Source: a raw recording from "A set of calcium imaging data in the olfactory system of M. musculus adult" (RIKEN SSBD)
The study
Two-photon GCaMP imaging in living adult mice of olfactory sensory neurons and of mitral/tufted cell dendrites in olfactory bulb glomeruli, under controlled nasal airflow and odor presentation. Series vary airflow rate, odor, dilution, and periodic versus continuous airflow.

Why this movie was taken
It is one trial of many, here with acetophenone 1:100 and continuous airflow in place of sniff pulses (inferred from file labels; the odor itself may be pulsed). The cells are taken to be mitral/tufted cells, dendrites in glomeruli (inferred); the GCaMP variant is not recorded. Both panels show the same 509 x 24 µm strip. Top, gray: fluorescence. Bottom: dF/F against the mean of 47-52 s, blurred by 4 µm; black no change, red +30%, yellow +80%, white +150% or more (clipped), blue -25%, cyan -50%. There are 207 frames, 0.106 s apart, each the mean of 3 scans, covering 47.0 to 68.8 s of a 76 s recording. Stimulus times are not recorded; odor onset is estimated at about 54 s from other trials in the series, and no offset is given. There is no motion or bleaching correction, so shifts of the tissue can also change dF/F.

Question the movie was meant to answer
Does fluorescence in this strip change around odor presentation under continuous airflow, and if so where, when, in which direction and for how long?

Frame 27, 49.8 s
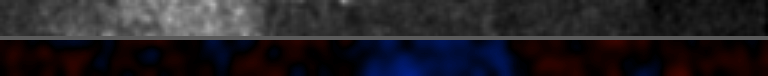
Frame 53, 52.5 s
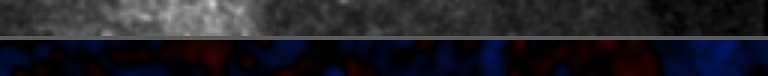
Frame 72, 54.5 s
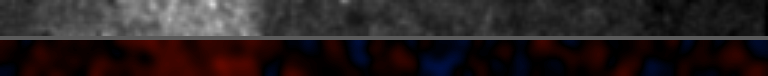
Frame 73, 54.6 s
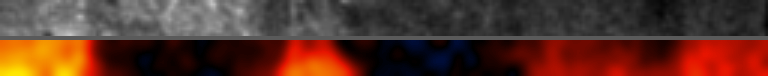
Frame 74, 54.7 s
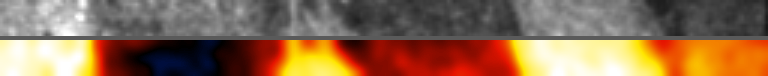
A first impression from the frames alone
The glomerulus with the clearest coherent pre-odor flicker is the one that joins late, peaks highest and holds a plateau. Seen: the stretch that dips as a unit at 49.8 s and brightens as a unit at 50.7 and 52.0 s has nearly the same borders as the late-joining, plateau-forming glomerulus. The notes describe the two but never link them. It is near rest at 54.6 s, when others have responded, then rises past the display ceiling. Inference: strong local excitation or electrical coupling could both synchronise its spontaneous activity and make its odor response delayed, regenerative and persistent, so resting flicker might predict plateau behaviour. A high rate of spontaneous release from its sensory axons is an alternative. One glomerulus in one trial cannot establish the link.

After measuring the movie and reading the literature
Resting flicker does not single out the lasting glomerulus
In one trial, the smell-processing unit whose response outlasted the odor flickered as a whole beforehand, but so did four of the other five units, and two of those flickered about as much or more for the size of their odor response without outlasting it, so this trial does not show that flicker predicts a lasting response.

The test that would settle this, comparing resting flicker with response persistence over many glomeruli and trials, could not be run: one trial, one persistent glomerulus, no companion movies.

A glomerulus gathers dendrites of mitral and tufted cells sharing one sensory input, so its resting calcium signal can vary as a unit. The first reader saw one glomerulus flicker before the odor, join late and stay lit, and asked whether flicker reveals the machinery behind the plateau.

The pieces are real. The glomerulus dips near 49.7 s and brightens near 51.0 and 51.8-52.1 s. Its halves agree (r = 0.85; best circular shift 0.31), and the flicker ends where the odor response ends. In-plane shifts are too small and unrelated to cause it. It reaches half-maximum 0.14-0.19 s after the other excited glomeruli, and at 64-66 s keeps half its peak while the other four are at rest.

Coherent flicker, however, is common: 5 of 6 units have it, and it survives high-pass filtering and a wider gap. Shared dF/F on the gray scale is 0.087 here, 0.088 in the right neighbor and 0.15 in the dim edge unit. Flicker divided by peak odor response, which cancels the unknown detector offset, is 0.0166, 0.0157 and 0.047. Those two start earlier and do not persist. Of four coherently flickering excited units one persists, so flicker is not sufficient for a plateau here.

Several measurements favor the first reader. Among the five excited units raw flicker is highest here, 1.46 times the neighbor's (interval 1.08-1.96). It also looks largest in the offset-included color panel. Flicker and persistence rank together at 0.8 (n = 5, p = 0.10), but four persistence values are near zero. On the plateau its raw flicker rises from 2.84 to 4.82, while flicker as dF/F falls. Neighbors are not wholly independent; four pairs correlate weakly to moderately, one negatively.

Averaging, smoothing and display scaling did not create the shared flicker: an unresponsive-at-rest unit gives near zero, and injected signals are recovered. The retained offset does influence which unit appears strongest.

Best account: common glomerulus-wide spontaneous activity, without a special link to the plateau (0.75). The shared fluctuation is seen; its neural origin, source and any coupling are untested. The nearest paper opened, PMC13116878, already describes glomerulus-specific basal activity with fluctuations; spontaneous transients and diverse response timing are also published. What would be new is the flicker-to-plateau link, which this trial neither supports nor excludes as a weak tendency. The source paper was not found.

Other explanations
1. Strong local excitation or electrical coupling gives flicker, delay and plateau together (first reader). For: G4 has all three; raw flicker tops the 5 excited units. Against: G5 and G6 match or exceed it per unit response, start earlier and do not persist; G2 flickers coherently and is suppressed. No mechanism test is possible here. Probability 0.1.

2. Spontaneous glutamate release from sensory axons drives flicker. For: PMC8059884 shows close but imperfect matching of spontaneous glutamate and mitral/tufted calcium transients. Against: in PMC3166066 olfactory nerve block left rat bulb unit spontaneous activity unchanged. Untested; a possible source of the common flicker rather than an alternative to it. Probability 0.4 as contributor.

3. Breathing or airflow rhythm. For: pre-odor peaks near 1.1-1.3 Hz in G4 and G5. Against: the odor-period rhythm is 1.66-1.70 Hz; pre-odor amplitude at 1.68 Hz is at the 17th and 6th percentile in G4 and G5, though at the 84th in G1. No respiration record; seven seconds is short. Probability 0.2 as contributor.

4. Motion, focus, laser noise or neuropil. Against: subpixel shifts, sharp borders, unit-specific traces. Focus was checked only by image correlation in G2, and no z record exists. Probability 0.05.

5. Late and persistent sensory input causes the delay and plateau. Varied onset and slow return of glutamate signals are published; untested here. Probability 0.5 for those two features.

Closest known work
Nearest: PMC13116878 (opened, passages). Two-photon imaging in awake mice of a glomerulus-specific basal calcium map, with ongoing fluctuations in active glomeruli and similar activity within a glomerulus. Same: glomeruli as units at rest. Different: mixed cell labeling, ratiometric indicator; passages read do not relate it to odor persistence. Left as new after this paper: only the proposed flicker-to-plateau link, which this trial does not support.

PMC8059884 (opened, passages): glutamate and calcium imaging of mitral/tufted cells; spontaneous transients largely match, and glutamate odor responses include slowly returning and facilitating forms. Different: passages read do not test flicker as a predictor.

PMC6597857 (opened, passages): mitral/tufted latency and duration vary beyond sensory input. Different: inhalation responses, not resting flicker.

PMC3166066 (opened, passages): rat bulb unit spontaneous activity survives olfactory nerve block. Different: single units, no imaging.

PMC5890244 (search opening only): sister mitral/tufted cells respond diversely.

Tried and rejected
- Processing as the cause. Each frame averages 3 scans, which lowers noise and hides faster events. Light smoothing could raise correlation between adjacent halves, but a 16 µm gap changes little. Gamma inversion and 8-bit display are shared by all units, yet G3 gives near zero. Blur and the 47-52 s baseline could not give unit-shaped borders. The retained offset does bias which unit looks largest (offset sweep). The 22 s excerpt limits rhythm tests and leaves the end of the plateau unseen.
- In-plane motion: rejected.
- Independent noise: rejected by split-half covariance and circular shifts.
- Slow drift: G5 and G6 survive a 1 s high-pass.
- Selection of noticed events: without them G4 dF/F falls from 0.087 to 0.067, per peak 0.0128, below G5's 0.0165.
- Insensitive method: injected 2, 5 and 9% signals in G3 recovered as 2.2, 5.0 and 8.9%.
- Unit size: 36 µm windows inside G2, G4, G5 and G6 give r mostly 0.7-0.9. Windows over the G4/G5 border and around the G2/G3 border drop to 0.02-0.16; one over the G5/G6 border does not drop as far (0.57).
- G4-G5 lagged correlation (0.45 pre-odor) not pursued: 17 lags scanned.
- Searches for resting flicker predicting persistence found none testing it.

